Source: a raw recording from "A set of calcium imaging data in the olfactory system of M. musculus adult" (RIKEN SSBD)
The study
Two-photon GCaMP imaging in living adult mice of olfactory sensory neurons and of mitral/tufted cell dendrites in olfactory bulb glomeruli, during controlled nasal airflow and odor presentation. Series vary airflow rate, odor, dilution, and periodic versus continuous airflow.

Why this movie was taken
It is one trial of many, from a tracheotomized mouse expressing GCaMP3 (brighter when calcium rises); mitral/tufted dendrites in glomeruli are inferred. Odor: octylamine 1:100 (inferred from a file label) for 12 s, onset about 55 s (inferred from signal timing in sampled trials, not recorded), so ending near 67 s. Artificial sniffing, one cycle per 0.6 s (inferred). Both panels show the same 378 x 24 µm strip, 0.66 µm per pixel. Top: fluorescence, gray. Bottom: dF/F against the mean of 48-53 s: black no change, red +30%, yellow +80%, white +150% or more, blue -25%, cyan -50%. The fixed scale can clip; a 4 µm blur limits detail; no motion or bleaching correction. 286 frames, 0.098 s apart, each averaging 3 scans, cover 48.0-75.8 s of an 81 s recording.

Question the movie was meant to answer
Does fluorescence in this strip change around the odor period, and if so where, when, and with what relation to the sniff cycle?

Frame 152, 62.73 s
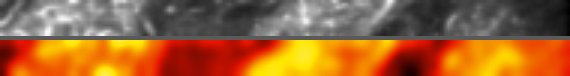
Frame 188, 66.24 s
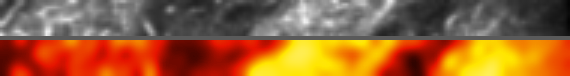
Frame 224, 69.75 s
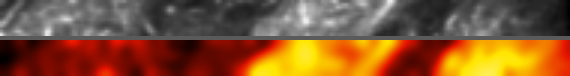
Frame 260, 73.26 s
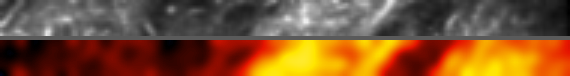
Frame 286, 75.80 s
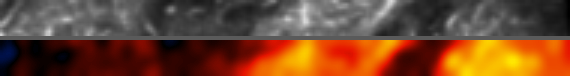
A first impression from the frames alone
After odor the pulses disappear but calcium stays near the in-odor trough level, so a tonic drive outlives the phasic one. Seen in the movie and measured in the notes: the dim territory swung by nearly 30% per sniff during odor, with early troughs near +60%. By 69.75 s its rhythm falls to a few percent, yet it stays near +70% until about 73 s and is still near +62% at the end. If each pulse were simply followed by passive calcium clearance, losing the pulses should let calcium fall well below the old troughs within a second or two. Instead it settles at or above many of them. The center keeps a similar plateau but returns to its small pre-odor sniff ripple. Inference: either slow input continues (retained octylamine, persistent sensory-neuron firing, recurrent excitation), or inhibition that deepened the in-odor troughs is released when the pulses stop. The background does not predict a phasic-tonic split that differs between neighbours.

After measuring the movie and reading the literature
After odor, sniff pulses fade before calcium
In one trial, when a 12-second smell ended, one patch of the mouse olfactory bulb stopped pulsing with each artificial sniff within about two seconds but stayed almost as bright for about six more seconds, while the patch next to it dimmed further and kept pulsing strongly for about four seconds.

This is one trial, with no repeat available, and the claim holds in one of the two patches named. Cause is untested. A fair test of slow calcium clearance came out against my first rejection of it: if drive may decline freely during odor and stops at 69 s, a fast-plus-50-second kernel fits the dim patch to rms 0.029 and the centre to 0.043.

What is seen: during octylamine, two neighbouring patches, presumed glomeruli, rise and fall at 1.668 Hz, the artificial sniff rate. The last full pulse peaks at 67.2 s. In the dim patch the rhythm falls from 0.29 to 0.06 and 0.03 in windows starting at 68.5 and 69.5 s, and from 69 s is indistinguishable from off-frequency noise. This is true of 22 of 22 columns, which are not independent. Its mean, 0.72, is at or above 19 of 19 in-odor troughs at 69-71.5 s, but only 9 of 19 at the end. The centre differs: its rhythm exceeds the pre-odor ripple in 30 of 30 columns, and its mean is at or above only 4 of 19 troughs, then none. It nevertheless remains above half its in-odor mean.

Processing is unlikely to create this. Averaging three scans keeps 96% of a sniff-rate rhythm; the 4 um blur affects both patches alike; the excerpt stops at 75.8 s, so return to baseline is unseen. Baseline normalisation scales rhythm and mean together. Apparent shift is small and the left patch returns nearly to baseline. No motion or bleaching correction was made.

Two readings remain. Sustained input, from retained octylamine, continued sensory firing or bulbar persistence, fits with few parameters (rms 0.055 dim, 0.130 centre) and better than constant pulses with slow clearance (0.125, 0.237). Slow clearance instead needs a 50-second store in these patches while the left one decays in 6 seconds, and a threefold fall in mean drive while dim pulses stay constant. I favour sustained input at 0.65. Release from inhibition was not tested and is not needed. Airflow had not stopped, since the centre still pulsed.

The record holds no source text, and searches did not find the paper. The nearest paper I opened, PMC13066794, shows long-lasting, odor-specific signals in mouse M/T glomerular dendrites; PMC3761593, on an odor afterimage, could not be opened. What is left as new is the timing: rhythm lost before mean in one patch and not in its neighbour.

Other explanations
1) Slow calcium or indicator clearance (about 0.3, raised after): for, a 50 s decay in both patches and the free-drive fit; against, within-sniff falls of 0.28-0.36 (effective constant about 0.8 s), the 6.1 s left-patch decay, and the required threefold fall of drive at constant pulses. The centre's mean does fall during odor, which suits a falling drive.
2) Bulbar persistence (recurrent excitation, mitral afterdepolarization): explains a patch-specific plateau without rhythm; nothing here separates it from a peripheral source. About 0.15. Persistent firing is documented in accessory-bulb mitral cells (PMC4684409), not shown here.
3) Inhibition deepening in-odor troughs, then released: not tested directly; not needed by the tonic-plus-pulse model. About 0.05.
4) Focus, drift or brightness: small shift; left and dark-gap structures do not show the plateau. Dim and centre textures do not return to pre-odor form, as expected for a persistent response but also for a local change. About 0.05.
5) Delivery: a slow odor tail in the tubing could explain the centre's fading rhythm. Alone it does not explain the dim patch losing rhythm at 0.7 unless its sensory input is saturated or tonic. Part of the peripheral explanation, not excluded. Airflow did not simply stop, since the centre still pulses.

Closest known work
Nearest opened: PMC13066794 (passages read): mouse M/T glomerular dendrites, two-photon GCaMP6f, 5 s odors with PID-verified timing; odor identity decodable through the 50 s interval. Same: compartment and long post-odor signal. Differs: inverted (anticorrelated) OFF patterns, whereas here the same patches remain high; no resolved sniff cycle in the passages read. Left as new: in one trial, loss of the sniff rhythm before loss of the mean, differing between two neighbours.
PMC3761593 (Patterson, Lagier, Carleton 2013; tried, not in the open collection; known only by title and citing text): '... persist as an odor afterimage'. Whether it separates sniff-locked from tonic parts could not be checked.
PMC3610170 (passages read): M/T calcium modelled as summed sniff responses with habituation; no tonic term or post-odor plateau in the passages read.
PMC5960692 (passages read): Drosophila receptor axons and projection-neuron dendrites show odor-specific post-odor calcium. Differs: insect, no sniffing.
PMC4684409 (passages read): accessory-bulb mitral cells fire persistently after brief input. Differs: other system, no sniff rhythm.
PMC3578271 (passages read): juxtaglomerular OFF responses; transient, other cells.
PMC3027679 (passages read): flow rate affects odorant sorption; no post-odor plateau in the passages read.
PMC4672005 and PMC5517565 (passages read): nothing on the tonic-phasic split after odor found there.

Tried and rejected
Display clipping: none after odor in the centre. Drift/focus: small shift. Phase cancellation: per-pixel rhythm also lost. Three-scan averaging keeps 0.957 of a 1.668 Hz rhythm and cannot remove it. My first rejection of slow clearance was too strong: it assumed constant pulses; with free drive it fits, so it is now kept as a rival. Linear-gray traces overstate dF/F because display black level is unknown; used only for shape and shift. Late phase shift after 71.5 s: dim amplitude 0.036 is no greater than off-frequency 0.043; the centre's shift was not pursued. One script failed and was repeated. Model parameters in a check often sit at bounds; the unrestricted drive fits in a check are overfitted and not used.

